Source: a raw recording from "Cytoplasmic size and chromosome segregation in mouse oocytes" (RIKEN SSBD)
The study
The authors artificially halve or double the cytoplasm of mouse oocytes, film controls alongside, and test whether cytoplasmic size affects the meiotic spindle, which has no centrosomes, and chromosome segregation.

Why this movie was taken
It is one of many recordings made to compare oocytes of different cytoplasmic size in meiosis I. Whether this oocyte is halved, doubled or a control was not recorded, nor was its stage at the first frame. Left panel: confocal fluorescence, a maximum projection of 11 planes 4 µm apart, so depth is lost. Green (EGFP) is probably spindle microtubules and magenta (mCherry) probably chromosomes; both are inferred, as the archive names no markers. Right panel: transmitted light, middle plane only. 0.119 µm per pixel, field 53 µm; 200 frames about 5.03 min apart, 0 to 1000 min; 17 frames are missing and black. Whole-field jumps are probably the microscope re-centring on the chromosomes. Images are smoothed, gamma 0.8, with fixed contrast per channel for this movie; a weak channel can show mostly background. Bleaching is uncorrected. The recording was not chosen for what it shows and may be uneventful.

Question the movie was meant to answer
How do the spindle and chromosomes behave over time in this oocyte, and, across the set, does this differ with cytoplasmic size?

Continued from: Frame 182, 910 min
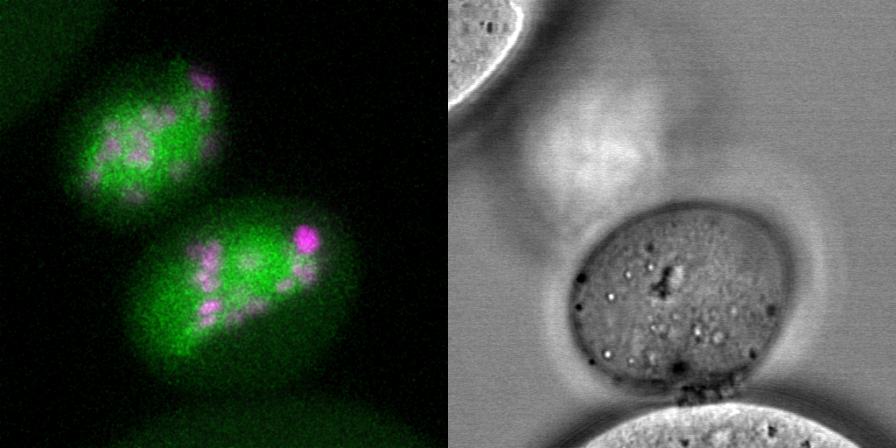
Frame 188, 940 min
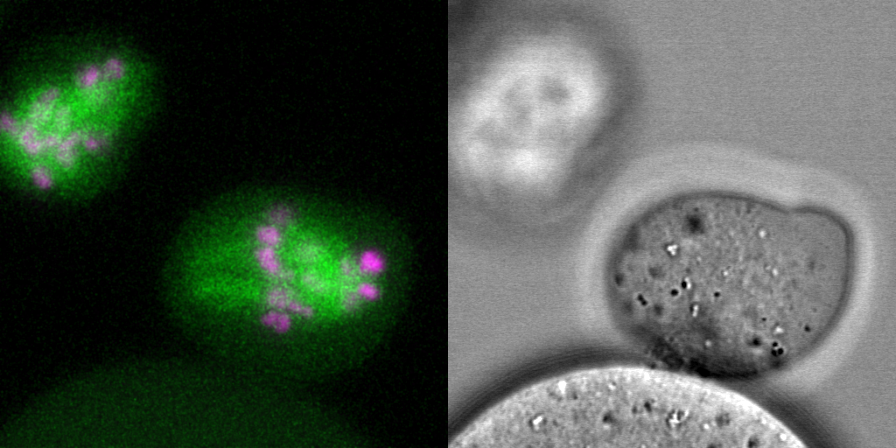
The polar body remains in its metaphase-like state, and a better view now shows a straight plate. By 940 min most chromosomes form a band about 13 µm long and 3–5 µm deep. The stranded bodies stay about 12 µm away, so sister separation has still not begun. The bent band seen earlier was probably a plate viewed obliquely. The stranded clump now resolves into two bright bodies with dimmer ones beside them, which weakens the idea that it had fused.

The chromosome-free half-spindle, always the weaker half, is starting to lose microtubule signal. It falls from about 75% to 65% of the other half's brightness from about 925 min, and by 940 min only separate bundles stand out. The spindle keeps its length, so local microtubule loss is likelier than tilt, although that half may simply lie deeper.

The spindle and its contact with the oocyte both turned roughly 30° the same way, so the cell is mainly rolling. A granule-poor bulge over the stranded pole reappears from 920 min and shows a notch on one side by 940 min, without a furrow. This supports a lasting actin-rich cap, perhaps edged by myosin.

The neighbouring body came into focus at 920–925 min as a separate round cell about 18 µm across beside another large cell, consistent with that cell's own polar body.

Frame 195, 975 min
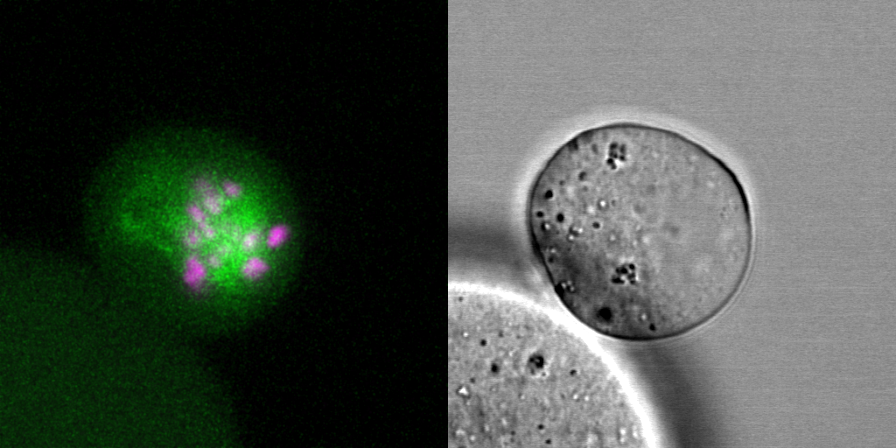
The polar body stays in its M-phase-like state, with no sign of anaphase or re-forming nuclei. Its plate sat about 11 µm from the stranded chromosomes through 960 min, then about 8–9 µm by 970–975 min, as the band loosened, the visible spindle shortened and the cell's outline changed from roughly 29 by 22 µm to nearly round. Granules and focus changed too, so the spindle is probably tilting in depth as the cell rolls, rather than the stragglers finally congressing.

The bulge over the stranded pole was conspicuous at 945 min, tapering with an indentation on each side, but the edge is smooth by 970–975 min even though in sharp focus. It may have relaxed, or rolled out of this plane; the granule-poor zone beneath persists, as an actin-rich cap could allow.

The chromosome-free half-spindle has thinned further to a few dim, curved bundles, at about 60% of the other half's brightness. Most of this loss came by 955–960 min, while the spindle was still seen side-on, so tilt alone explains it poorly. Microtubules are probably being lost where no chromosomes sit to sustain them, although greater depth could also dim that half.

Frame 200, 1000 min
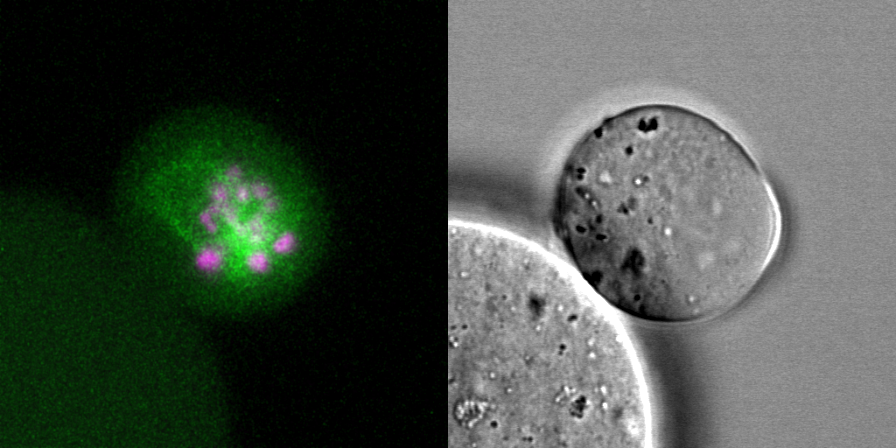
The polar body ends the recording still in an M-phase-like state, with condensed chromosomes, no sister separation and no re-formed nucleus about 370 min after its spindle became bipolar. The bodies near the stranded pole now lie about 7 µm from the main group in this view and do not retreat. That group is a loose arc around bright microtubules, probably the plate seen obliquely, so the shorter gap is probably continued tilt rather than late congression. The chromosome-free half-spindle remains dim, a thin cone of bundles, so its microtubules have not recovered.

The cortical bulge over the stranded side reappears with a notch at 985–990 min, is nearly smooth at 995 min and stands out again at 1000 min. Such quick switching, with changing focus and granules, favours a lasting bulge cut at different depths over repeated relaxation.

For the study's question, this recording gives anaphase I timing, but the oocyte's own meiosis II outcome and chromosome count remain unknown.

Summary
A mouse oocyte builds its spindle without centrosomes: microtubules grow around the chromosomes, and motors probably sort them into two poles. This oocyte lost its nuclear envelope within about 5 min. Its microtubule ball grew through 60 min, elongated from about 85 min to 35 µm by 151–166 min, then shortened in view and was clearly bipolar by 251 min. The bivalents gathered centrally between 231 and 276 min but never held a tight plate, and one strayed poleward, clearest at 307–322 min. Homologues separated between 422 and 427 min, as expected when separase cuts arm cohesin, and were 25 µm apart by 432 min. A furrow, probably actomyosin-driven, left only a thin neck by 452 min, and the midzone microtubules were gone by 528 min.

Both chromosome sets stayed condensed without visible nuclei. The oocyte's set opened around a new microtubule ball by 538–543 min, still without visible poles when last seen around 593 min. The polar body made a bipolar spindle by 633 min and a plate by 709 min, with chromosomes stranded near one pole, and showed no anaphase by 1000 min. Its chromosome-free half-spindle thinned from about 925 min.

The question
The movie partly answers how this oocyte's spindle and chromosomes behave. Frames from 5 to 251 min show spindle assembly, 271–422 min show loose alignment, and 422–452 min show segregation, with anaphase about 7.0 h after envelope breakdown. Two compact sets formed without visible midzone laggards, but the projection cannot confirm correct chromosome numbers. Frames at 528–593 min show only early meiosis II assembly; later frames follow the polar body.

It cannot show whether cytoplasmic size matters: this is one oocyte of unrecorded treatment. Its apparent diameter of about 60 µm fits a halved cell without proving it. Two other recordings of the same date, L24 and L44, show oocytes about 55 µm across that entered anaphase roughly 6.7 and 7.7 h after breakdown, so this timing is not unusual. A third, L15, held a tighter plate without anaphase to its end at 998 min. Their treatments are unrecorded too, so comparison across the labelled set is needed.

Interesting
1. The polar body behaved like a small oocyte, building a spindle and plate and staying condensed to the end. It probably inherited enough Cdk1 activity and arrest factors such as Emi2. I am confident of the spindle, less so of arrest. It is not unique: the polar body in L24 also built a spindle with a plate and a stray chromosome, whereas the one in L44 kept its chromosomes scattered and probably degenerated. A Cdk1 sensor and parthenogenetic activation would test the arrest. A neighbouring, smaller body here, probably another polar body (about 18 versus 26 µm), showed no plate; sizing many would test a volume effect.

2. The polar body's cortex bulged over its stranded chromosomes, first at 663–668 min and repeatedly from 739 to 1000 min. Chromatin may induce an actin cap, or the spindle may push. I am moderately confident the bulge lasts. Imaging F-actin and myosin, with Arp2/3 inhibition or microtubule depolymerization, would separate these.

3. Anaphase I began from a band about 12 µm deep, which could mean a permissive checkpoint. Confidence is low to moderate, because tilt can widen the band. Kinetochore tracking in 3D with a Mad2 reporter would test whether unattached kinetochores remained.

